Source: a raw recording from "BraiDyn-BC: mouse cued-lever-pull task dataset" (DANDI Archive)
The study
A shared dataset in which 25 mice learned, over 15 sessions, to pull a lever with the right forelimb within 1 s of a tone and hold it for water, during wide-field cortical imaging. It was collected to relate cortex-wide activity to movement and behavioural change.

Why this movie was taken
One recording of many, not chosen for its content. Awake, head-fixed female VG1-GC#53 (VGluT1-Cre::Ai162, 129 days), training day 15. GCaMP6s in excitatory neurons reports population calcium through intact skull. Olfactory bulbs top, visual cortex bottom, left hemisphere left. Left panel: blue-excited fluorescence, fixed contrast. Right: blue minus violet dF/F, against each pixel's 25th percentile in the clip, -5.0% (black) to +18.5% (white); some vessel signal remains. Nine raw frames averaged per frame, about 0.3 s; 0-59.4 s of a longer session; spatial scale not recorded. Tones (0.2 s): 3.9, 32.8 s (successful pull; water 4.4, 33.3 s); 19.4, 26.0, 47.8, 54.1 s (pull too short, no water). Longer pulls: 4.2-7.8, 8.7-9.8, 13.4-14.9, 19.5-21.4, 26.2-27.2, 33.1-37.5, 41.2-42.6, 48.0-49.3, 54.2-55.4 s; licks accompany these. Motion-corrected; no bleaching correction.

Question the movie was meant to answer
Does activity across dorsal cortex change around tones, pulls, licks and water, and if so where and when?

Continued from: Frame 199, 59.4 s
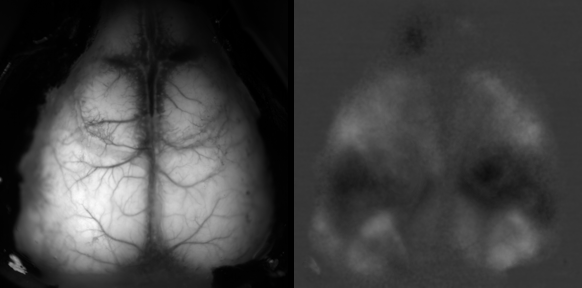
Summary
Excitatory populations across dorsal cortex alternate between a movement-linked somatomotor state and posterior or medial states. Around pull onsets (4.2, 20.1, 26.4, 33.3, 48.3, 54.6 s; uncued 13.8, 41.4 s), most cortex brightens in both hemispheres, partly inflated by blood residue. Limb/trunk somatosensory cortex then stays active through holds (to 7.5 and 37.8 s) and sometimes past release (29.1, 43.5 s), when the load sensor is high and brief lever contacts are logged. Across the clip, limb activity follows body load closely (r = 0.83 over 2 s bins), fitting touch, proprioceptive and postural input. The olfactory bulbs usually trail cortex by about 0.6-0.9 s, perhaps through sniffing.

Between pulls, when the mouse is mostly still, limb/trunk cortex drops to its lowest levels while medial frontal, retrosplenial and visual populations activate in varying order (17.7-19.2, 24.6-24.9, 40.5-41.1, 45.3-47.4, 52.5-53.4 s). Frontal and retrosplenial cortex also jump at 32.1 s. Visual cortex can surge with medial frontal cortex low (22.8, 50.7 s). By 59.4 s right limb/trunk and barrel territories were low while lateral frontal and visual foci were active, a different combination.

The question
Partly. Activity clearly changes around pulls: it rises broadly near onset, then concentrates in limb/trunk and anterolateral cortex during holding and after release (4.2-7.5, 20.1-21.6, 27.0-29.1, 48.0-49.8, 54.6-56.7 s). Uncued pulls at 8.7, 13.4 and 41.2 s recruit similar limb patterns, so neither tone nor water is required.

A tone response cannot be isolated, because pulls begin within about 0.3 s. At 3.9 s the sample containing the tone shows almost no change and the jump comes with the pull; at 47.7 s limb cortex rises in the tone sample, but recovery had already begun. Licks accompany pulls, so anterolateral activity is only plausibly mouth-related. No distinct water response emerges: there are two rewards, both during longer holds. Large changes also occur without logged events (18.3, 22.8, 32.1, 46.5 s).

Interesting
1. Medial frontal and retrosplenial populations repeatedly coactivate while limb/trunk cortex is low (18.3, 40.5, 46.5 s), mostly with body load at 0.2-0.3 of average, and do so in an earlier session of this mouse too. This could be a stillness-related internal state. I am fairly confident it recurs, but unsure of its cause. Align the whole session to pupil, face and respiration recordings, with stronger hemodynamic correction.

2. The visual cortices surge within one 0.3 s sample, collapse and recover with unequal timing (right alone at 52.2 s; smaller foci on both sides at 59.4 s). Similar surges occur in this mouse at rest without tones, so they are not task responses alone. Some collapses are faster than GCaMP6s decay in other mice (PMC4177405), so blood probably contributes. Eye movements, uneven visual input or local dynamics could cause the rest. Track both eyes, repeat in darkness, and map visual areas.

3. Left, probably forelimb, activity shifts into posteromedial limb/trunk cortex in two long holds and one uncued pull (4.8-6.3, 14.1-15.9, 33.6-36.6 s), but not in the failed pulls at 48.0 and 54.2 s, where both parts fade together. This could reflect forelimb feedback followed by postural adjustment. Confidence is modest: the left bias was absent in other pulls here and in this mouse's day 12 session. Map the body by touch, track all limbs, and compare left- with right-limb pulling.

